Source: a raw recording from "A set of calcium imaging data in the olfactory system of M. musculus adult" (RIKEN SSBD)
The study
The authors use in vivo two-photon GCaMP imaging in adult mice to record sensory neurons, their axon terminals in olfactory bulb glomeruli, and mitral/tufted (M/T) cells, comparing activity during nasal airflow and during odors at several dilutions.

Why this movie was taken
It is one of many odor trials, not chosen for what it shows. A tracheotomized mouse with GCaMP3 in M/T cells (dendrites in glomeruli, inferred) receives artificial sniffing, one cycle per 0.6 s (inferred), and valeraldehyde 1:100 (inferred from the label) for 12 s. Onset is not recorded; about 55 s is inferred from other trials, so the odor would end near 67 s. Both panels show the same 346 x 24 µm strip, 0.66 µm per displayed pixel after 3x enlargement. Top: fluorescence (gray). Bottom: dF/F against 48-53 s, blurred by 4 µm; black no change, red +30%, yellow +80%, white +150% or more, blue -25%, cyan -50%. Frames are 0.096 s apart, each a mean of 3 scans, covering 48.0-75.9 s of an 81 s recording. Motion, bleaching and detector offset are uncorrected; no single structure is labelled.

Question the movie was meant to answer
Does M/T fluorescence change around the odor period or with the sniff cycle, and if so where, when and in which direction?

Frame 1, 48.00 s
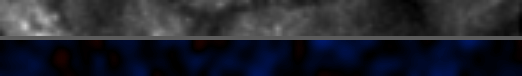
Mitral and tufted (M/T) cells, the output neurons of the olfactory bulb, are probably near their resting state here. Each typically sends one apical dendrite into a single glomerulus, where its tuft receives glutamate from sensory axons that share one odorant receptor. Periglomerular and short-axon cells restrain that input, and granule cells inhibit the lateral dendrites deeper down. GCaMP3 brightens when spikes and synaptic input let calcium into the dendrites; it dims only if inhibition or loss of drive lowers calcium that was already elevated by ongoing firing. Because the mouse breathes through its trachea, artificial sniffs set the nasal airflow. Airflow alone can drive sensory neurons, partly through their mechanosensitivity, so the M/T cells may already carry a sniff-locked rhythm onto which valeraldehyde will add excitation or suppression.

Resting fluorescence is uneven, with brighter, mottled patches that probably are dendritic tufts of several glomeruli and darker gaps that may be vessels or cell-poor borders. Against the baseline, which includes this moment, the strip is at or slightly below zero, with only a few tiny weak positive spots. No glomerulus-sized patch is activated. The shallow, widespread dip could be a low phase of the sniff cycle, but noise or slight motion could also produce it.

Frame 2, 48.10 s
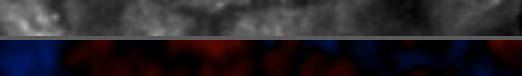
The M/T cells show no clear response here, and this is still well before the inferred odor onset. Over one 0.1 s step, the bright tuft-like patch at one end of the strip slips further below baseline, from about -3% to -7%, while the patches in the middle rise weakly above it and the far end stays mixed. Opposite signs in neighbouring patches could mean that M/T cells of different glomeruli peak at different phases of the sniff, as other recordings in the bulb have shown.

The change is only a few percent, so it needs a cautious reading. GCaMP3 loses its calcium with a half-time of about 0.13 s at body temperature (PMC4630588), so lost drive or inhibition could lower a patch by this much in one step. The tuft's texture also shifts sideways by almost 0.5 µm, however, so tissue motion or a small focus change probably contributes. This mixed pattern weakens the idea of one strip-wide low phase; only a repeat near every 0.6 s would support sniff locking.

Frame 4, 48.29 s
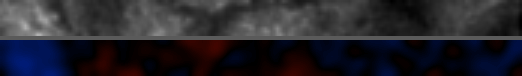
The M/T cells still show no odor-like response, and most of the strip only flickers around its resting level. The bright tuft-like patch at one end is the exception: it has stayed below baseline for about 0.2 s and its dip has deepened or spread slightly, while the weak rise in the middle patches breaks up and the far end drifts just below zero.

A dip that persists is less likely to be shot noise and fits GCaMP3's slow dimming better than a one-step drop would. Calcium left in these dendrites by an earlier sniff may be clearing, perhaps helped by periglomerular inhibition of the tuft. A slight focus shift could mimic this, since the patch's bright spots hold roughly their places but blur a little. At 0.6 s per sniff, a cycle-locked dip should reverse within the next few tenths of a second; a lasting one would favor drift or a slower change in baseline activity.

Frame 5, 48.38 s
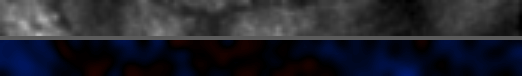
The M/T cells remain near rest, with no glomerulus-wide activation. In the bright tuft-like patch at one end, the dip is shallower and has pulled back from the patch's inner edge, though most of the patch is still below baseline. The weak rises in the middle patches have faded further, and the far end is slightly lower, most clearly beside the dark gap.

A partial recovery within 0.1 s is possible for GCaMP3, which brightens faster than it dims, so a new sniff could be starting to return calcium to that tuft. The change is no larger than the flicker between earlier frames, however, so it does not establish a sniff phase. A bright spot at the patch's edge keeps its position, which argues against a sideways shift over this step but not against a small focus change. The retreat slightly weakens the case for steady drift or sustained inhibition.

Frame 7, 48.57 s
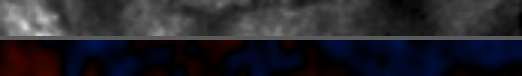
The M/T dendrites in the bright tuft-like patch at one end may have just taken in a small pulse of calcium. The patch stays below baseline through 48.48 s, when most of the strip is also slightly low, then turns weakly positive almost throughout within one 0.1 s step. The rise largely stops at the patch's inner border, while the middle stays mixed and the far end mostly low. One glomerulus's tuft brightening alone would fit a shared burst of airflow-driven sensory input, and GCaMP3 can rise this fast.

The timing does not yet support sniff locking: 48.57 s is nearly one 0.6 s cycle after the first frame, when this patch was not raised. Its bright spots hold position but look sharper, so a return to focus could produce the same change. The partial recovery suggested at 48.38 s was premature, since the patch was still low 0.1 s later. A calcium rise should decay over several hundred milliseconds; an immediate drop would favor motion or noise.

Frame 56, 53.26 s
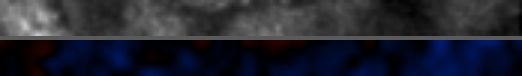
The M/T cells now reveal a faint rhythm at the sniff rate, with glomeruli apparently taking turns. Since 48.57 s the whole strip has pulsed by only about ±3%, but regularly: rises at 48.86, 49.34, 49.91, 50.58, 51.15, 51.73, 52.40 and 52.97 s are about 0.6 s apart. The bright tuft-like patch is less regular. It stays low at 51.15 s while its neighbours rise, then gives two larger pulses of about +15% at 52.20 and 52.78 s, one sniff apart. The middle patches rise only as each tuft pulse declines, peaking near 52.40 and 53.06 s; the far end joins the first of these but stays low in the second. By 53.26 s the strip is near or slightly below baseline again.

This repeat is what airflow-driven input would produce, and it makes the 48.57 s rise more believable as calcium. The tuft leads the rest by 0.1-0.2 s. Glomeruli could differ in how quickly airflow drives their receptor neurons, or in how strongly periglomerular inhibition delays their M/T cells. The tuft's fading over roughly 0.4 s fits GCaMP3 clearance. Sideways tissue movement carries no comparable rhythm, but a focus change locked to the nasal airflow remains possible, especially because dim areas between patches pulse too. The return to low signal means no sustained activation, as expected before the inferred odor onset.

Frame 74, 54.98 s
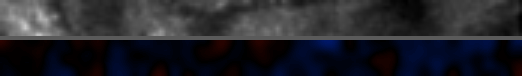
The M/T cells keep pulsing weakly with the sniffs just before the inferred odor onset, and these pulses are shared by most of the strip. After the last pulse near 52.97 s, the strip rises again at 53.54, 54.21 and 54.78 s, once per 0.6 s and by only about 3% each time. In the latest cycle nearly the whole strip is low at 54.50 s. The bright tuft-like patch starts to rise at 54.59 s, the middle patches follow by 54.69 s, and most of the strip is weakly raised at 54.78 s. By 54.98 s it is back near or slightly below baseline.

The unbroken pacing strengthens the case for sniff-driven sensory input. The tuft leads by about 0.1 s in this cycle, which is also its average lead over the pre-odor cycles, so the order of firing seems fairly stable even though the tuft's pulse size varies. The rise also includes dim areas between patches, so out-of-focus fluorescence, or small focus changes tied to the airflow, probably contribute. No sustained activation precedes the odor.

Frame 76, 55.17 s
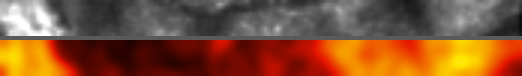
The M/T cells have begun what looks like the odor response: valeraldehyde probably reached the receptor neurons with one inhalation, and their glutamate is now driving calcium into the M/T dendrites. From near baseline at 54.98 s, the bright tuft-like patch and the far end both reach roughly +30% by 55.07 s and about +60-80% by 55.17 s, far above any earlier pulse. Fine texture brightens largely in place, so motion cannot explain most of this.

The drive is selective. The middle patches stay near zero at first, then rise only weakly to about +10-20%. The far end pulsed no more than the middle before the odor and rose with it, about 0.1 s after the tuft; now it rises with the tuft and as strongly, as expected if its glomeruli receive receptors sensitive to valeraldehyde. The weak middle rise could be poorly matched receptors, delayed input or out-of-focus light. The dark gap's large percentage gain is probably also spillover over a dim baseline. Whether inhibition will curb the response is not yet visible.

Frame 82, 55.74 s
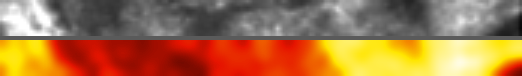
The M/T cells now follow what looks like a second odor-laden sniff before calcium from the first has cleared. The bright tuft-like patch peaks near 55.26-55.36 s at about +80%, sags to roughly +50% by 55.55-55.64 s and rebounds at 55.74 s. The far end dips less, then climbs to its highest level yet, well above +100%. The two upstrokes are about 0.67 s apart, close to one sniff, so sniff-locked drive gains support. GCaMP3's slow clearance, perhaps with continuing input, would let successive sniffs build on each other. The tuft's deeper trough could reflect stronger periglomerular inhibition, or some focus motion.

The middle patches run late: they peak at 55.45 s, at about +50% in the patch nearer the far end and +35-40% in its neighbour, and are still falling when the tuft and far end rebound. This repeats the lag of the first odor sniff and weakens the earlier suggestion of out-of-focus light, at least from those neighbours. Slower or weaker receptor input, or delaying inhibition, is more likely.

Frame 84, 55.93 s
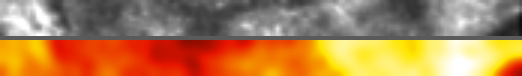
The glomeruli answer the second odor-laden sniff in sequence. M/T dendrites in the bright tuft-like patch hold near their rebound level at 55.83 s, then slip to about +60% by 55.93 s. The middle patches turn upward over the same steps, from roughly +20% to +30% in the patch nearer the tuft and from about +40% to +50% in the other, close to their first odor peaks. Neighbours moving in opposite directions with little shift in texture makes a whole-field focus change or light spread from that tuft unlikely.

The tuft has now led in both odor sniffs, as in the pre-odor pulses, so a repeatable phase difference regains support. Weaker or slower receptor input, or early periglomerular inhibition, could delay the middle cells.

The far end does not sag with the tuft: its core reaches about +150%, the top of the scale. Stronger, longer valeraldehyde drive probably lets calcium accumulate there, although uncorrected detector offset makes percentages hard to compare between patches.

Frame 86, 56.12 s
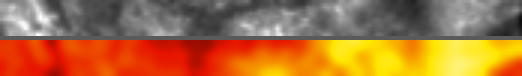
The M/T cells are between odor-laden sniffs, and calcium from the second one is now clearing in the same order it arrived. Dendrites in the bright tuft-like patch continue down from about +60% to +35%, below their previous trough of roughly +50%. The middle patches peak later, near 56.03 s: the one nearer the far end reaches about +60%, and +70% at its brightest, before easing slightly, while its neighbour holds near +35%. This repeats their lag behind the tuft.

The far end finally turns down, its core falling from about +150% to +110%, so its calcium was not simply accumulating without limit. Receptor input probably fades between inhalations, while periglomerular inhibition or receptor neuron adaptation could explain the tuft's deeper trough. The tuft loses almost half its signal in 0.2 s, which GCaMP3 can follow at body temperature (half-time about 0.13 s, PMC4630588), so focus motion is not needed to explain the drop, and the middle's opposite trend through 56.03 s argues against a uniform shift. If sniffing paces this response, the tuft should rebound near 56.3-56.4 s.

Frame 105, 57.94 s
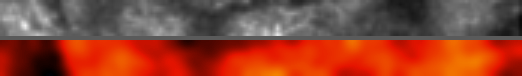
The M/T cells have settled into a smaller, sniff-paced odor response that now looks like adaptation. The bright tuft-like patch, which first reached about +80%, peaks near +45% at 57.55-57.65 s and falls to about +10% by 57.94 s, close to baseline along its inner edge. The far end, which now peaks almost together with the tuft, reaches about +80% (+90% in its core) at 57.65 s, below its early +150%, and falls to about +45% without emptying. Its troughs and the tuft's are about 0.6 s apart, matching the inferred sniff period.

The middle patches run far out of step with both, lowest at the tuft's peak (about +15-20%) and highest at 57.84 s (+30-40%) as the tuft empties. Their lag, about 0.2-0.25 s, is much the same as in the first odor sniffs, but it is more than a third of a cycle, which supports glomerulus-specific sniff phases. They keep more of their early amplitude, so the decline is not uniform bleaching. Receptor neuron adaptation or feedback inhibition from periglomerular cells could weaken the early-firing glomeruli most. The tuft's texture softens at its troughs, so focus motion may deepen its swing.

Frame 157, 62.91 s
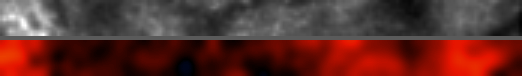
The M/T cells still follow the sniffs, but over five seconds of presumed odor they have lost most of their sustained calcium. The far end now peaks near +50% and falls to about +15%, against roughly +95% and +55% before. The middle patches have faded most, from +40-50% at their peak to about +15-20%. The bright tuft-like patch still reaches nearly +50%, drops to or slightly below baseline by 62.81 s, and rebounds within 0.1 s. This corrects the suggestion that early-firing glomeruli weaken most: the late middle cells have now declined further.

Such uneven loss is hard to explain by bleaching alone. Receptor neuron adaptation probably cuts the drive, while growing periglomerular or short-axon-cell inhibition could suppress the late-firing cells. The phase order survives: the middle's small rise comes about 0.2-0.3 s after the tuft's peak, so timing differences between glomeruli outlast the drop in amplitude. The tissue just inside the far end rises and falls with it, perhaps sharing its input, although spillover over dim tissue could contribute.

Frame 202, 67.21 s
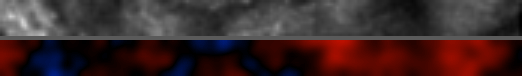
The M/T cells stay sniff-paced until about 66.6 s, then appear to lose much of their drive near the inferred odor end. At 66.63 s the bright tuft-like patch still reaches about +45-50% and the far end about +35-40%. Both fall to near baseline by 67.01 s, with the tuft's inner edge dipping below it. The next upstroke is weak: at 67.21 s, about one 0.6 s cycle after 66.63 s, the tuft is only near +10-15% and the far end near +20%.

Less valeraldehyde in the inhaled air would explain a smaller receptor input while airflow continues to pace it; adaptation alone should not cut the response so abruptly. One weak cycle could still be chance or focus motion.

The middle patches peak at about +20-25% at 66.82-66.92 s, so their lag survives and their earlier decline has levelled off. Small negative areas in the dim tissue between them could be inhibition, bleaching or drift.

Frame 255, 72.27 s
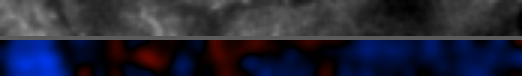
The M/T cells have lost their odor drive, and several glomeruli now sit below their pre-odor level. The bright tuft-like patch fell to about -15% within 0.7 s of the last weak upstroke and has stayed there, at -15 to -20% in its core, with almost no sniff pulse. The weak upstroke at 67.21 s was therefore probably the start of a real decline rather than a chance weak cycle. The far end is only about 6% low and still pulses by about ±4% every 0.6 s, rising from -10% at 71.98 s to -3% at 72.17 s and falling again. The middle patches stay at or just above baseline.

Sniffs therefore still pace the far end as they did before the odor, while the tuft is nearly silent. If the tuft's dip is calcium, these cells must have carried ongoing activity during baseline, which is now withheld. Adapted receptor neurons could be sending less glutamate, or lingering periglomerular and granule cell inhibition could be silencing the cells.

Bleaching would not by itself explain a dip that is so uneven. In the middle, a curved process stands out within a small positive spot bordered by dips, and the tissue now lies about 1 µm from its pre-odor position, so displacement or focus drift probably contributes there; persistent activity is uncertain.

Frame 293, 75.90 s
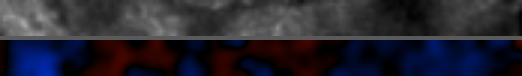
The M/T cells remain without odor drive, but most of the strip still follows the sniffs faintly. Weak rises have recurred about every 0.6 s since 72.27 s (72.75, 73.32, 73.99, 74.56 and 75.14 s), and another comes now. The strip is mostly low at 75.33-75.52 s. The bright tuft-like patch starts easing by 75.52 s, still below baseline. The middle patches turn upward after 75.52 s, reach about +5% near 75.71-75.80 s, +10% at their brightest, and begin to slip by 75.90 s; the far end approaches baseline over the same steps and then dips again. This matches the weak rhythm seen before the odor, when the far end also rose with the middle and just after the tuft. Airflow probably still paces these cells, although focus motion locked to the airflow could add to so small a swing.

The tuft's deficit has eased from about -15% to -8%, and its own sniff pulse is barely returning. Slow recovery of adapted receptor neurons, or waning inhibition, would explain that; bleaching alone would not reverse. Drift remains possible, especially around the curved middle process, where rises and dips still sit side by side.

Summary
Mitral and tufted (M/T) cells receive sensory input through dendritic tufts in glomeruli, where local inhibition shapes it; GCaMP3 reports the resulting calcium. From 48 to 55 s these cells stayed near rest, with a faint rhythm of about ±3% every 0.60 s across most of the strip and a few larger pulses (+15%) in the bright tuft-like patch. By 55.07-55.17 s, valeraldehyde had probably reached the receptor neurons. The bright tuft rose to about +80% and the core of the far end to about +150% by 55.9 s, while the middle patches responded later and more weakly (+35-55%).

Calcium then followed the artificial sniffs: 20 pulses about 0.6 s apart from 55.3 to 66.6 s, then one weak pulse near 67.1 s, superimposed in the far end on a declining plateau. The tuft and far end peaked nearly together, and the middle patches about 0.2 s later. Receptor adaptation and growing inhibition are plausible causes of the decline; in related work, habituation to a 30 s odor was traced mainly to the receptor neurons (PMC4585128). After about 67.5 s the odor drive was gone. The tuft sat near -15% and the far end near -6%, the middle stayed near baseline, and the weak rhythm continued outside the tuft. By 75.90 s the tuft had recovered only to about -8%.

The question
Yes, with a caveat about cause. Fluorescence rose across nearly the whole strip during the inferred odor, most strongly at the far end and in the bright tuft, from 55.07 s to about 67.3 s. Compare 48.00 s with 55.74 s, and see the kymograph. This timing matches the inferred odor and recurs in three sibling trials, although no recorded onset confirms it. Sniff-period modulation is clear during odor, with patches out of phase at 57.94 s. It is also present without odor: before and after, most of the strip pulses at 0.60 s by a few percent in all four trials. Sideways motion does not share that rhythm, but airflow-locked focus change cannot be excluded, so how much of the weak rhythm is calcium is not settled. Fluorescence fell below baseline after odor in the tuft and, less, at the far end. The tuft starts each trial equally bright and dips each time, so lasting bleaching is not the cause; suppression cannot be fully separated from a focus change.

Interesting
1. Odor changes who fires with whom. Before and after odor the far end pulses with the middle, about 0.1 s behind the tuft; during odor it moves to within 0.05 s of the tuft, while the middle falls about 0.2 s behind. All four trials agree. Well-matched receptors may bring input earlier in each sniff, while inhibition or weaker input delays the middle. Confidence is high for the shift, low for the cause. Image receptor terminals and M/T tufts together, then vary sniff rate and block GABA receptors.

2. The far end loses its plateau faster than its pulses. Troughs fall from about +40% at 58.0 s to +5-10% by 66.4-67.0 s, while pulses shrink only by about half; the tuft's pulses barely shrink over the same time. Adaptation may remove sustained drive but spare each inhalation's input; clearance from an initially large calcium load could contribute. Confidence is moderate. Repeat at several dilutions and record spikes.

3. The tuft undershoots after odor (about -15% for several seconds) and loses its sniff pulse. This could be withheld ongoing activity. The tissue slowly shifts by about 1 µm during and after odor, which moves patterns sideways too little to produce the dip, but depth is unknown. Confidence is low to moderate. Compare no-odor trials, use a calcium-independent reference dye with motion correction, and stop the airflow to test for baseline drive.

